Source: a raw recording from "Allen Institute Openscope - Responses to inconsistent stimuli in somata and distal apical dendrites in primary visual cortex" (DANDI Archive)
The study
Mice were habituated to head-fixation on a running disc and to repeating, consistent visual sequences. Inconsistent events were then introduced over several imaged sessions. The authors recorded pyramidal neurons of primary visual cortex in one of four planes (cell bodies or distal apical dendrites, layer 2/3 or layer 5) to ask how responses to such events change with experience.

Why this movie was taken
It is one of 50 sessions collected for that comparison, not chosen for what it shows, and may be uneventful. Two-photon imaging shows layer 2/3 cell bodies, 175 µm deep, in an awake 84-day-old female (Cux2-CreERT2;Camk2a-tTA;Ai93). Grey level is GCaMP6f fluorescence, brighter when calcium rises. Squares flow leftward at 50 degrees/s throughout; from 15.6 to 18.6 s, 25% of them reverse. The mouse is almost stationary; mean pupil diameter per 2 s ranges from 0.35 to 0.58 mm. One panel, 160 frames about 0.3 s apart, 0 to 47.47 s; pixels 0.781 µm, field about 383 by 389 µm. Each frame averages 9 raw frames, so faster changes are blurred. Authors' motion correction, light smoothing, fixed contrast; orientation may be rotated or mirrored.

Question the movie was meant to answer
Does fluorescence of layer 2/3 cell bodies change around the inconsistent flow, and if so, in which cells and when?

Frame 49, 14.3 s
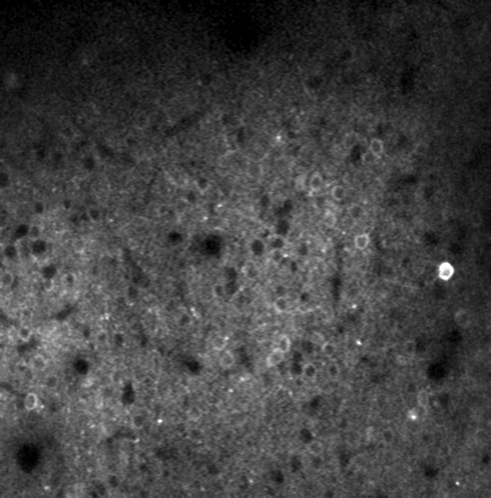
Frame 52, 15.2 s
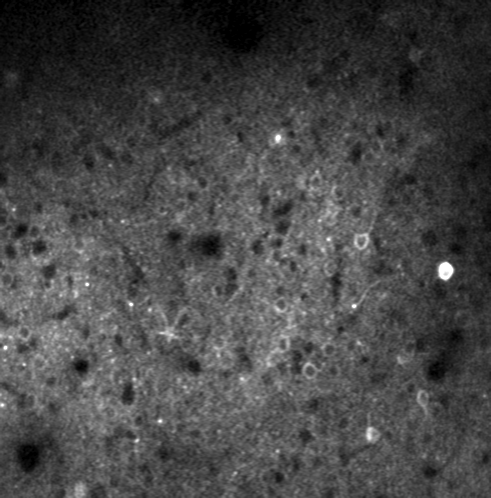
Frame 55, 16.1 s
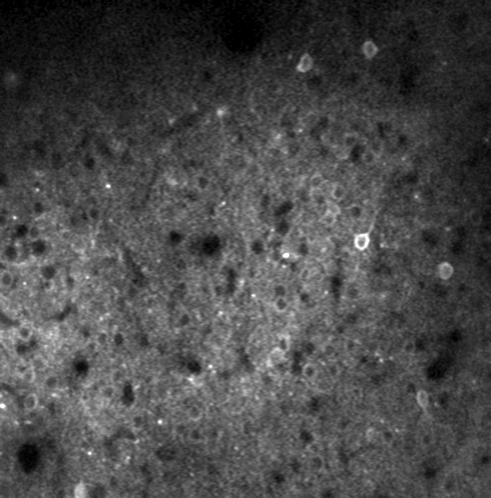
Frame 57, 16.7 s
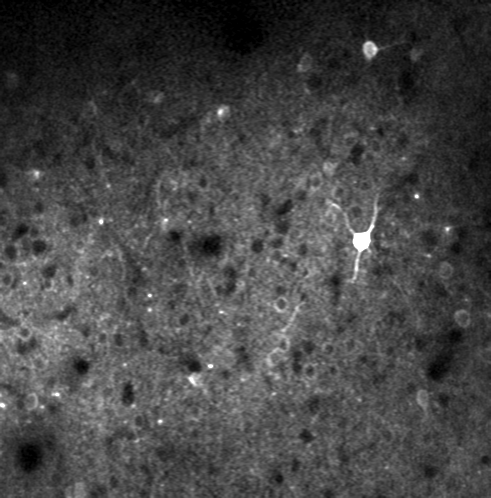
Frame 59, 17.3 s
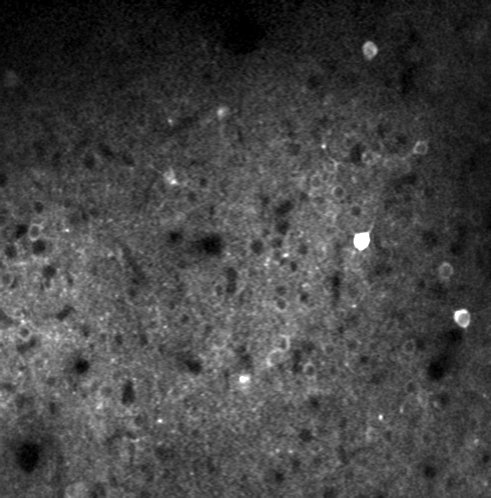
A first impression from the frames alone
The burster falls silent during shared rises and restarts as each one ends. Seen in frames: the burster is quiet from about 13.4 to 18.8 s, spanning the largest neuropil rise, and flares at 19.1 s, when neuropil is back at rest. It is faint or dark in the sampled frames from 40.0 to 46.0 s, spanning the second rise, and saturates at 46.9 s, when neuropil is again at rest. It is nearly invisible at 35.8 s (neuropil about 6% up) and saturates at 36.4 s as neuropil falls. It is bright at 25.1 s, dim at 25.7 s (about 4% up) and bright again at 26.9 s. Note 10 treated only the first silence and linked it to the reversal; the later ones occur under consistent flow. Inference: a strongly active layer 2/3 pyramidal cell may be coupled inversely to population activity, for example through inhibition recruited by arousal, with release when the rise ends. In other work cortical cells differ widely in coupling to the population, and some are suppressed by arousal. The pattern was found after the fact in four episodes of one cell. The silences begin before the rises, so chance is possible.

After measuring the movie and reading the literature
One busy neuron pauses when its neighbourhood brightens
In one 47-second clip, one very active nerve cell out of 59 signal sources measured in mouse visual cortex produced its bursts almost only when the surrounding tissue was dim, but a single cell in a single clip cannot show why, and chance is not excluded.

What could not be tested comes first: the full session, the same cell on another day, and inhibition itself. This is one cell in one 47 s clip.

A layer 2/3 cell beside a small dark gap bursts every few seconds, lighting its soma and basal dendrites. The first reader noticed that it goes quiet when the field brightens. The pixels bear this out. Its two longest silences, 5.7 and 7.8 s, contain the two largest rises in soma-excluded neuropil, +17.8% and +13.0%, and it restarts when neuropil is within about 1% of rest. Of six episodes with neuropil above 5%, none holds an event. With a permissive threshold, 2 of the 20 frames above 6% do.

The correlation with neuropil is negative in both halves of the clip, and the cell is the most negative of 59 units. But the cell was chosen after the fact. Corrected for choosing the lowest of 59, p is 0.048 for deconvolved events and 0.069 for the raw trace. Without the two large rises the deconvolved effect remains (p=0.009), while the raw trace does not (p=0.65).

Other results restrain the reading. Against other somata the link is not significant (p=0.056 to 0.12) and is absent outside the big rises. The unclipped dendrite trace did not confirm it (r=-0.03). The second silence starts 5.4 s before its rise, so the rise did not begin it.

Could the processing have made it? Each frame is one plane, not a projection. Averaging nine frames blurs order within 0.3 s, so cause cannot be read from timing; averaging two or four frames more leaves the correlation negative (-0.35, -0.42). The fixed display ceiling clips burst peaks but not silences. The short excerpt is the main danger: it holds only two large rises. Lateral movement, offset and row crosstalk are excluded; axial movement remains a small worry because a focus proxy falls with neuropil.

The proposed mechanism fares less well. Arousal suppression predicts fewer bursts with a wide pupil; burst rate and pupil correlate at +0.21, and the longest silence falls when the pupil is small. Recruited inhibition and release are untested.

It did not repeat: two days later the field shows no active cell at that spot, and 0 of 253 units in five other movies is comparable.

The source passages I read do not plot coupling to neuropil. Minorities anticorrelated with the population are known; PMC6458908 is the nearest paper opened. What is left as new is a single, borderline-significant example with its mechanism open.

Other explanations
Chance alignment of two intrinsic pauses with two rises, cell chosen after the fact: about 29%. For: only two large rises, corrected p near 0.05, silence 2 precedes its rise, soma-population tests not significant. Against: deconvolved neuropil effect survives removing both rises (corrected p=0.009).
Stimulus effect (flow content suppresses this cell and drives others): about 5%. For: first silence overlaps the reversal. Against: it starts 2.2 s earlier; later episodes occur under consistent flow.
Imaging artefact (axial movement, offset, crosstalk, motion correction): about 5%. For: focus proxy tracks neuropil (-0.72). Against: gap and local structure preserved, lateral shift ≤0.2 px, dip in all bands, abrupt restart with dendrites lit.
The cell itself suppressing its neighbours: about 1%. For: neuropil is lowest at burst frames. Against: the dip is field-wide and order is unresolved.
Epileptiform events causing the rises: unlikely. PMC5604087 reports them in 1 of 7 Cux2;Camk2a-tTA;Ai93 mice, but brief; these rises last seconds.

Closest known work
Nearest opened: PMC6458908 (passages). In mouse medial prefrontal cortex a substantial proportion of neurons fire anticorrelated with the population on slow, not fast, timescales, tied to arousal; it cites V1 work finding only very few neurons with negative fast coupling (Okun 2015) and V1 groups negatively coupled to arousal (Vinck 2015; Stringer 2018). Same: a minority negatively coupled. Differs: electrophysiology, other area, slower fluctuations, arousal-linked. LEFT AS NEW: only one example in calcium imaging of a bursting L2/3 V1 cell, over seconds, without a negative pupil link.
PMC11934222 (passages): minority of anticorrelated neuron pairs in rat frontal cortex in nonREM sleep; differs in state, area, measure.
PMC5519560 (passages): mouse V1 L2/3 neuropil is spatially coherent and correlates with cells on average; no single negatively coupled burster in the passages read.
PMC12369306 (passages): rebound spiking of V1 pyramidal cells after optogenetic inhibition, anaesthetised; mechanism lead only.
PMC5604087 (passages): aberrant events in GCaMP6 lines; rival.
PMC7224697, PMC13171287 (abstracts only): population coupling varies across neurons.
Three further papers tried by recalled ids (intended as Okun 2015, Stringer 2019, Vinck 2015) are not in the collection; that work is known here only through PMC6458908.

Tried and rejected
Saturation: silences are unclipped, so their timing holds; a dendrite-based unclipped trace gave r=-0.03 (-0.18 without the rises), so it did not confirm the effect, perhaps because it is weak and mixed with neuropil. Projection, averaging, excerpting: see report. Drift, repeated frames, additive offset, row crosstalk rejected. Inconsistent flow as cause: later episodes lack it. Arousal suppression: pupil link has the wrong sign. Release by falling neuropil: only p=0.04. Same cell in sessions 3 and 5: none found, not registered. Checks and part of 13 failed on script errors and were rerun as 14 and 15.

